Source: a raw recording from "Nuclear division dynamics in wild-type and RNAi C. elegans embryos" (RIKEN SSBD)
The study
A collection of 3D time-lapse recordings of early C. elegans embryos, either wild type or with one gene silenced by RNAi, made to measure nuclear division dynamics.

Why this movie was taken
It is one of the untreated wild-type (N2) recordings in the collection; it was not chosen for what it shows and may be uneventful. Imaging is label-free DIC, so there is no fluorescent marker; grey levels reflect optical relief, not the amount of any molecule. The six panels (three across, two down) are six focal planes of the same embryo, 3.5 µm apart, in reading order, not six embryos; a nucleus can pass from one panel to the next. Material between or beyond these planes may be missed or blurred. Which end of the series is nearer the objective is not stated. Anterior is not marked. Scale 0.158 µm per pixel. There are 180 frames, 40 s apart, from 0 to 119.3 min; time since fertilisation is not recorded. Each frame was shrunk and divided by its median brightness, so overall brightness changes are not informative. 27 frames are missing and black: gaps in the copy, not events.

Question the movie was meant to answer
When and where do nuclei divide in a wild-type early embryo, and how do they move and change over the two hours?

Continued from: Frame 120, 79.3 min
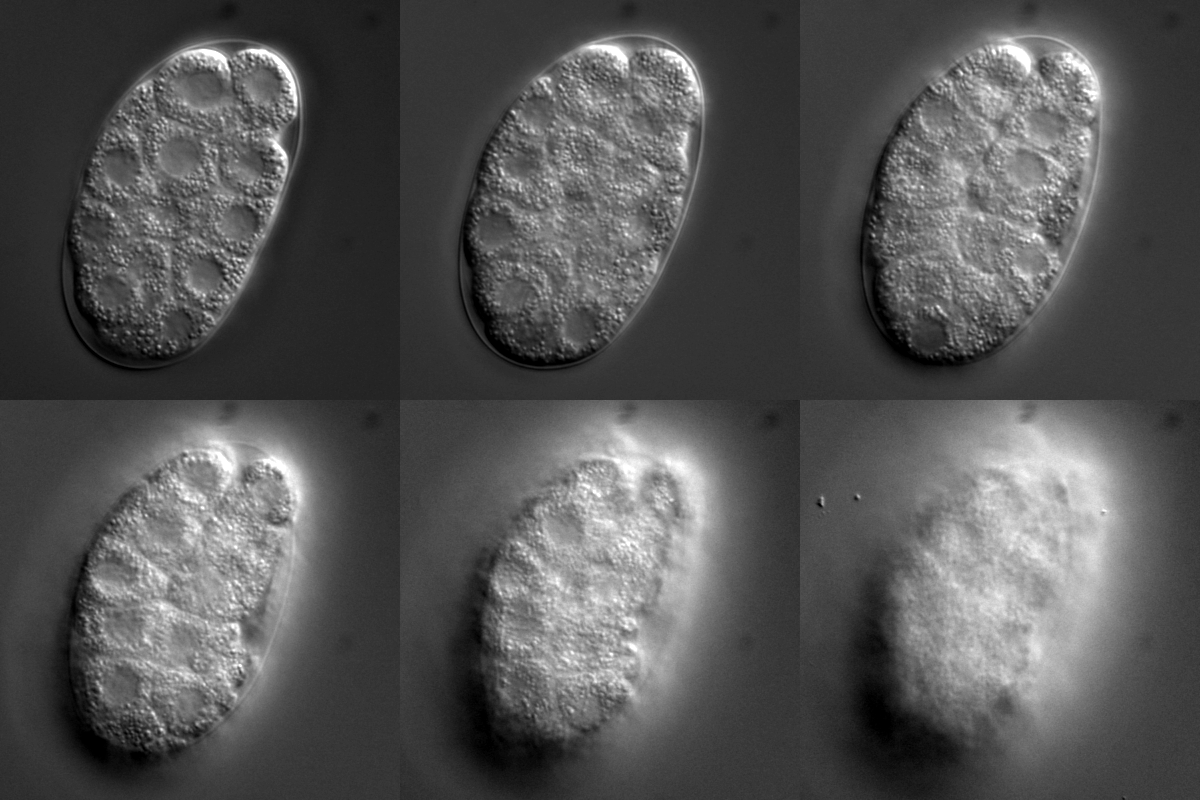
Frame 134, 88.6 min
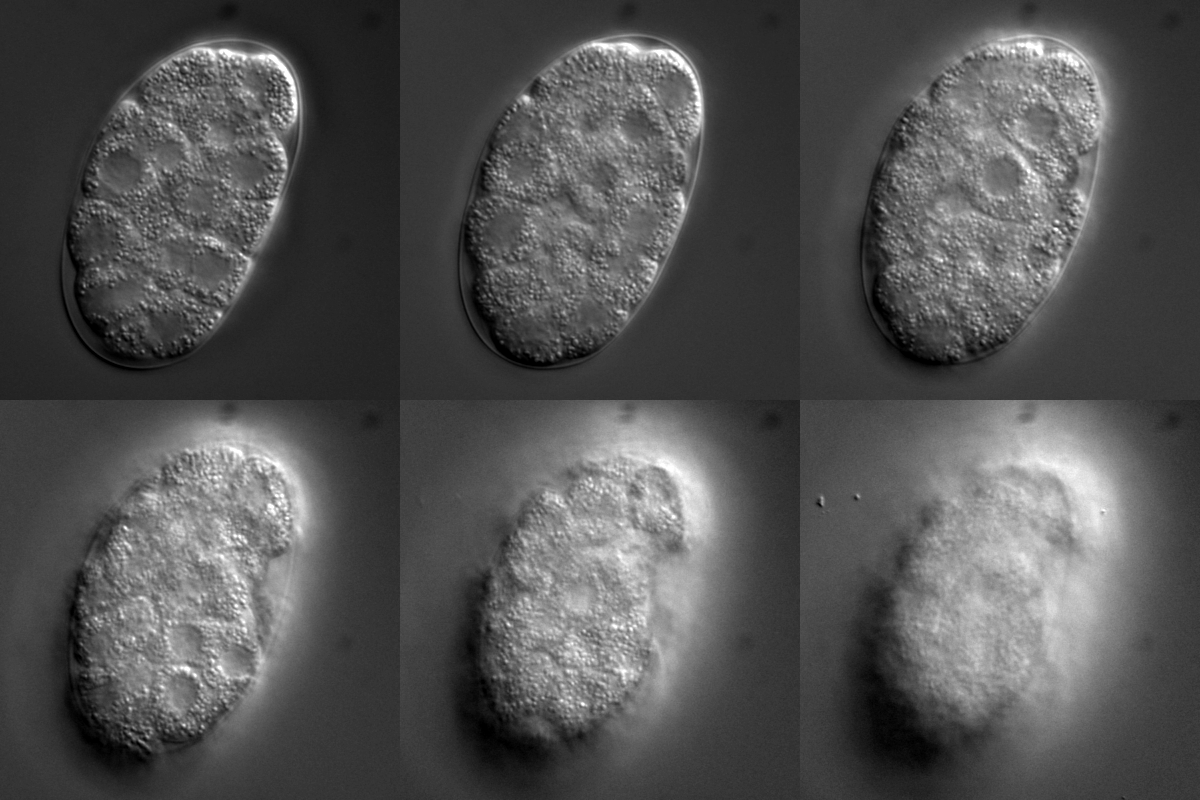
The embryo has begun another shared AB division, after Ca and Cp entered mitosis first, while one gut precursor moves inward. The two large posterior dorsal nuclei in plane one, probably those of Ca and Cp, are sharp at 80.6 min, blur by 82.6 min and are largely lost by 85.3 min; smaller nuclei occupy their place by 88.0 min. Many smaller AB nuclei remain distinct at 85.3 min, but by 88.6 min several have given way to broad or elongated granule-poor zones in bulging cells, probably mitotic spindles or separating daughters. This round follows the last by roughly 24 min, compared with about 17 min before, so the AB cycle is lengthening.

Two nuclei in plane three, probably Ea and Ep, stay intact. Ea's has shifted steadily away from the ventral surface by about 4 µm, and its cell now shows a rounded inner outline, while Ep's has moved little. Meanwhile a posterior cell, D or P4, stretches anteriorly along the ventral surface in planes four and five, beside the hollow. In other work, apical myosin contraction internalises Ea and Ep and neighbours extend over them [PMC3583717], so gastrulation has probably begun, though crowding from dividing neighbours could contribute. Two clear nuclei in plane four's anterior half, possibly MS descendants, also remain outside this mitotic round.

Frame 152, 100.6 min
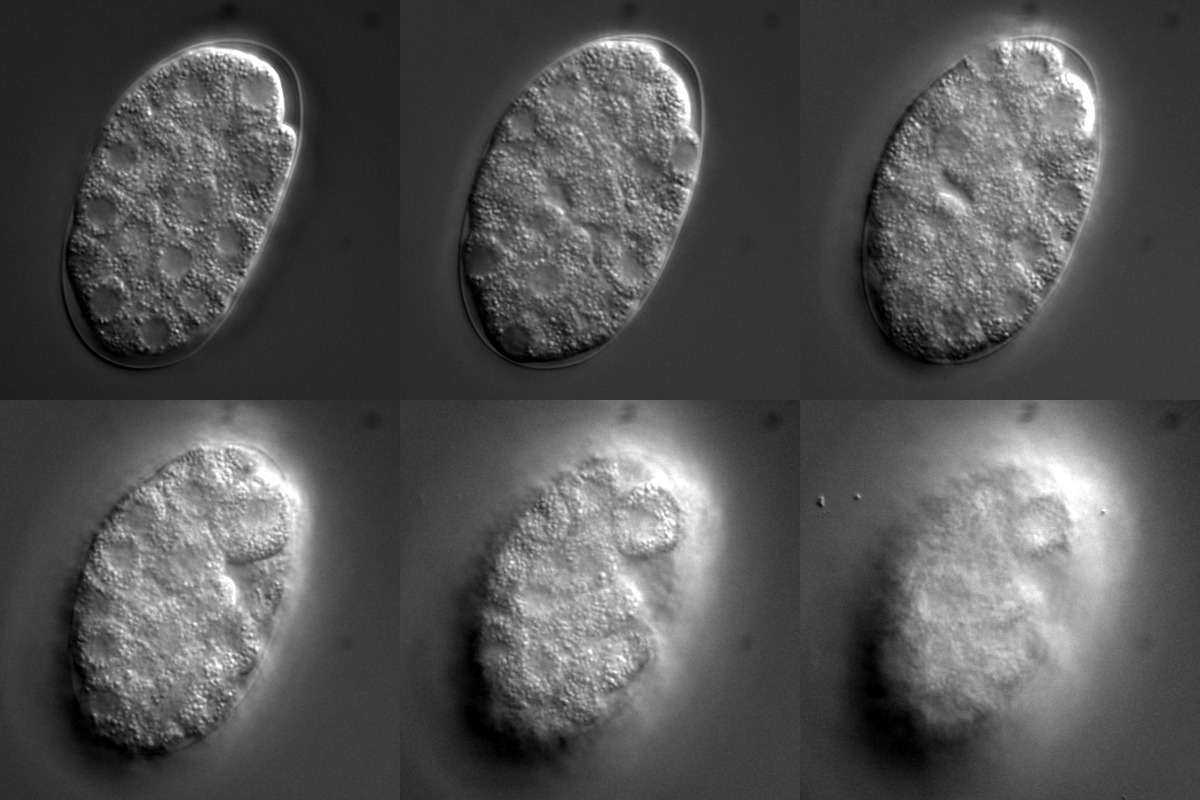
The embryo has completed the shared AB division and is probably near the 44–50-cell stage, with most surface cells back in interphase and the gut precursors now dividing inside. At 90.0–90.6 min bulging cells still carry broad clear zones and deep notches; smaller round nuclei replace many of them from about 93–94 min, and the outline has smoothed by 96.6 min. At 100.6 min the nuclei in plane one are distinct, implying resealed envelopes and renewed import, while relaxing cortices and adhesion probably flatten the surface.

Ea's nucleus continues inward, from plane three into plane two, and Ep's rises into plane two as well. Ea's loses its edge between 95.3 and 96.6 min and Ep's by about 98 min, so both probably entered mitosis roughly 40 min after E divided. In other work, Ea and Ep take about 40–42 min, nearly twice as long as MSa and MSp, through high WEE-1.1 [PMC4152275]. Their inward shift before dividing supports ingression, though cell membranes are not traced.

A granule-free cleft between interior cells is plain by 90–92 min in planes two and three, next to Ea, and persists. It is probably the small blastocoel.

The large posterior ventral cell, D or P4, rounds up but keeps its nucleus. A deepening ventral hollow now separates it from more anterior cells, probably reflecting gastrulation-related rearrangement.

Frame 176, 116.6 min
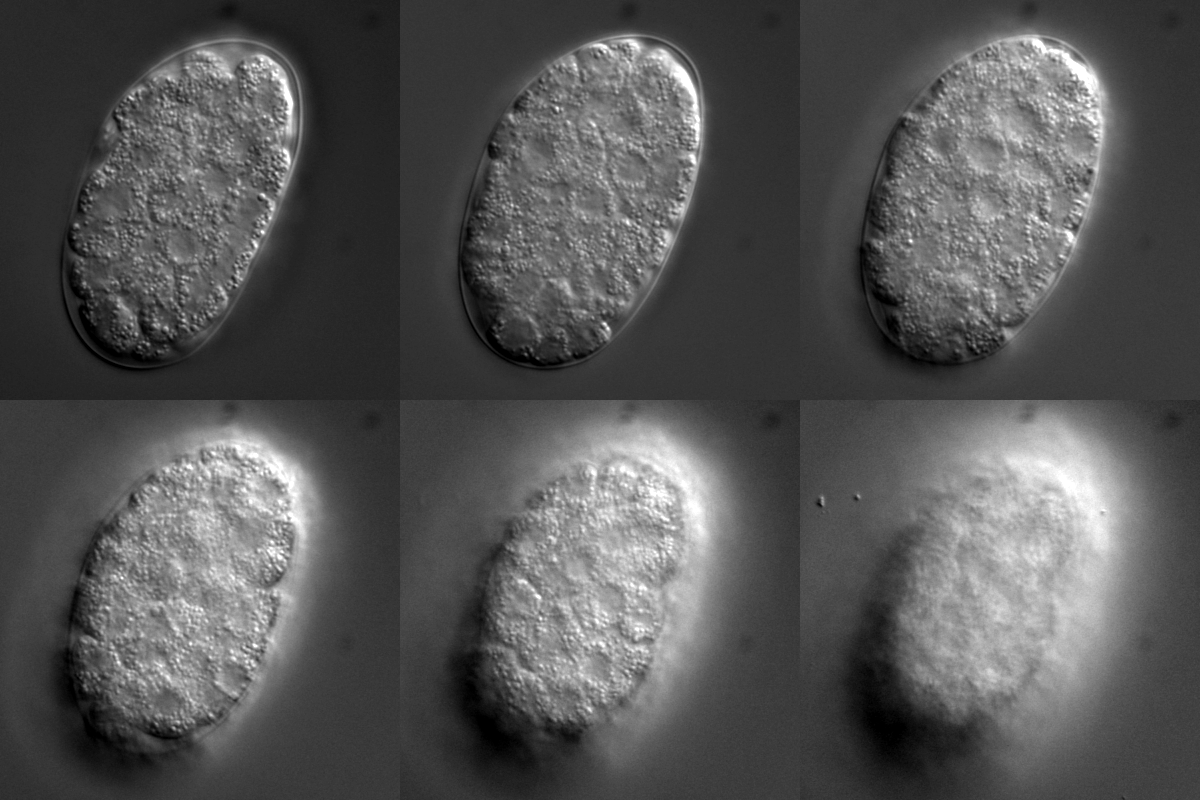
The embryo has closed its ventral hollow and is now starting another AB division. At 103.3 min the rounded posterior ventral cell still overhangs the hollow in planes four and five. Its nucleus fades between 103.3 and 104.6 min, and by 106.0 min two smaller lobes occupy its place, so it has probably divided, about 37 min after P3 did. That would make it D rather than the slower P4, although a neighbour moving in could look similar. Surrounding cells then fill the gap, leaving a nearly continuous ventral surface by 114.0 min. In other work, extensions from neighbouring cells, including Da and P4, converge to seal over the ingressed endoderm [PMC3583717], which makes gastrulation likelier here. The interior cleft is already inconspicuous by 103.3 min, perhaps because internalised cells now fill it.

Surface nuclei stay distinct until about 111.3–114.0 min. Many have now become hazy in plane one while cells bulge and notches deepen at both ends and along the dorsal margin, probably because mitotic cortical tension rounds them. This comes roughly 27 min after the last round, so the AB cycle is still lengthening. Round nuclei persist inside in planes two and three, perhaps in E or MS descendants following a slower clock.

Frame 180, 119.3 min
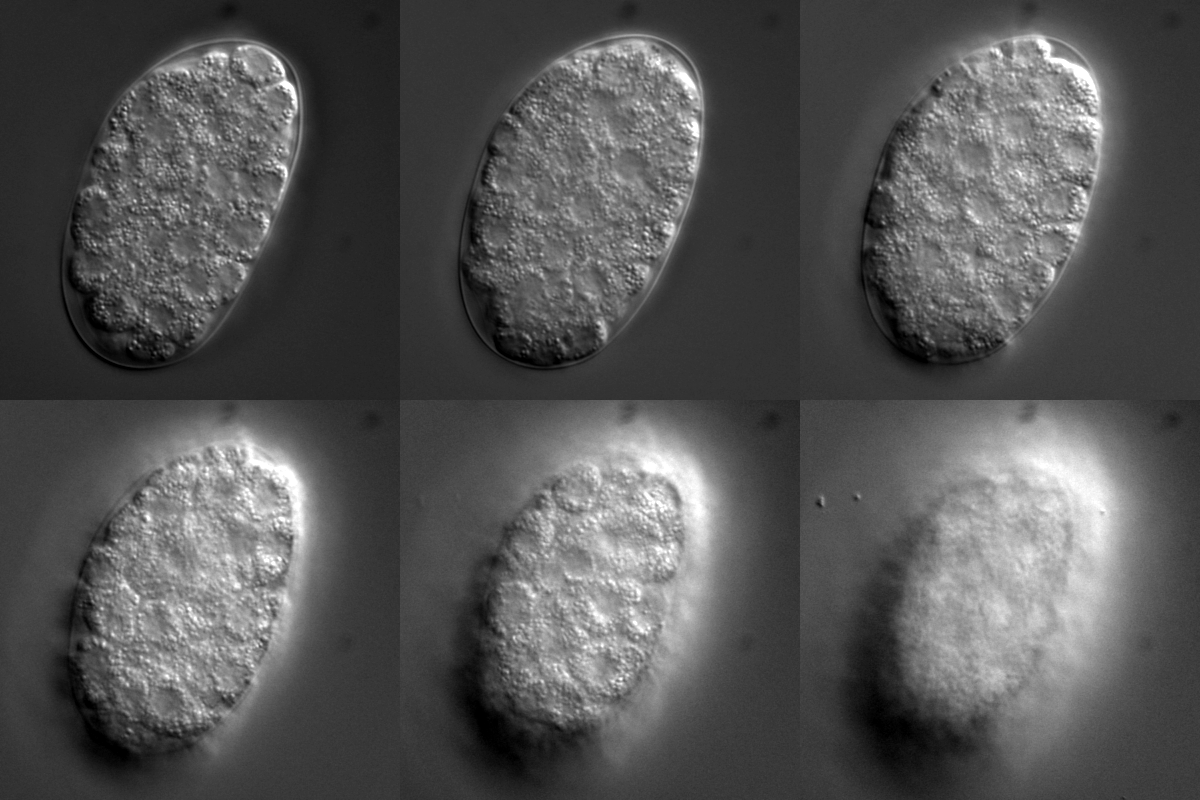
The embryo is carrying its AB cells through the round that began just before 116.6 min, and some are probably already separating into daughters. In plane five, hazy cytoplasm resolves by 118.6–119.3 min into a mosaic of small, granule-poor areas divided by granule-rich borders. These areas are probably late spindles or asters, or nuclei starting to re-form, but few have the sharp edge of a resealed nucleus. At one pole, a rounded cell in plane one becomes more clearly set off from its neighbour, while a notch in plane three deepens. A furrow or mitotic rounding could produce either change.

Along one flank, the deep notch in plane four becomes shallower as the cells beside it spread, so surface repacking accompanies division. At least two clear nuclear areas persist inside in plane three, supporting a slower internal clock. Those in plane two fade, through mitotic entry or movement out of focus. If this AB round completes, it should produce 64 AB cells; the recording ends before widespread nuclear recovery confirms it.

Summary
A one-cell *C. elegans* embryo divided its fixed volume on lineage-specific clocks while dynein-driven centration probably positioned its nuclei. The pronuclei met off-centre (0.0 min), centred and rotated (1.3), and the zygote cleaved unequally (5.3–6.0). AB furrowed at 19.3 min and P1 at 22.0, making four cells by 23.3. ABa and ABp divided near 32 min with a probable chiral skew, EMS at 37.3–38.0 and P2 at 40.7–41.3, giving C and a smaller P3. Largely synchronous AB rounds then fell near 47–49, 63–66, 86–90 and from about 113 min, when the recording ended before recovery. Between them MS (56.0), E (57.3), C (about 61) and P3 (66.0–68.6) divided in turn. From about 80 min Ea's nucleus moved inward, and a ventral hollow closed by 114.0 min, so gastrulation probably began.

The anterior–posterior axis stays the same throughout: the pole of pronuclear meeting, P1 and P2 also carries C and P3.

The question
The movie answers it well to about 28 cells. Nuclear loss, furrows and nuclear return can be timed for each founder cell, apart from gaps such as zygotic anaphase. AB divides along an oblique axis (18.7–21.3 min), P1 near the long axis (20.7–22.0), AB's daughters with a strong depth component (32.0–34.7), EMS nearly anterior–posterior (36.0–38.7), P2 obliquely (40.0–41.3) and P3 largely in depth (66.0–68.6). Nuclei re-form near new boundaries, enlarge, and often move toward cell centres; others travel with their cells, as ABpl's does for about 8 µm ventrally (39.3–43.3). Later nuclei are smaller. D and P4 are told apart only by timing. After about 80 min, gaps, crowding and blur leave individual AB names unresolved and ingression inferred from nuclei, not membranes.

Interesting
1. AB rounds lengthen from about 14–15 min to 15–16, 17, 24 and then 26–28 min. In other work AB cycle time rises as a power of falling cell volume [PMC4309120]. A rising nucleus-to-cytoplasm ratio, depleted replication factors or checkpoint activity could slow S phase. I am confident of the trend, not the cause. Histone and PCNA reporters, altered ploidy and *chk-1* RNAi would test it.

2. The gut precursors run on a separate clock. E divides only about a minute after MS, yet Ea and Ep enter mitosis near 96–98 min, some 20 min after the MS daughters divide, and Ea's nucleus first moves about 5 µm inward. This matches the WEE-1.1-dependent delay reported for E [PMC4152275]. The delay is not essential for gastrulation in that work, so the timing may simply share a cause with ingression. My confidence is fairly high on timing, lower on ingression. Membrane and E-lineage reporters, with *wee-1.1* loss, would test it.

3. The cell mass pulls back from both ends of the eggshell during four-cell interphase (28.7–31.3 min) and refills it as AB's daughters stretch (32.7). Confinement may therefore vary with the cell cycle. It could add to the chiral cortical flows reported to skew AB spindles [PMC7394549]. My confidence is moderate. Eggshell removal, controlled compression and myosin inhibition would test it.

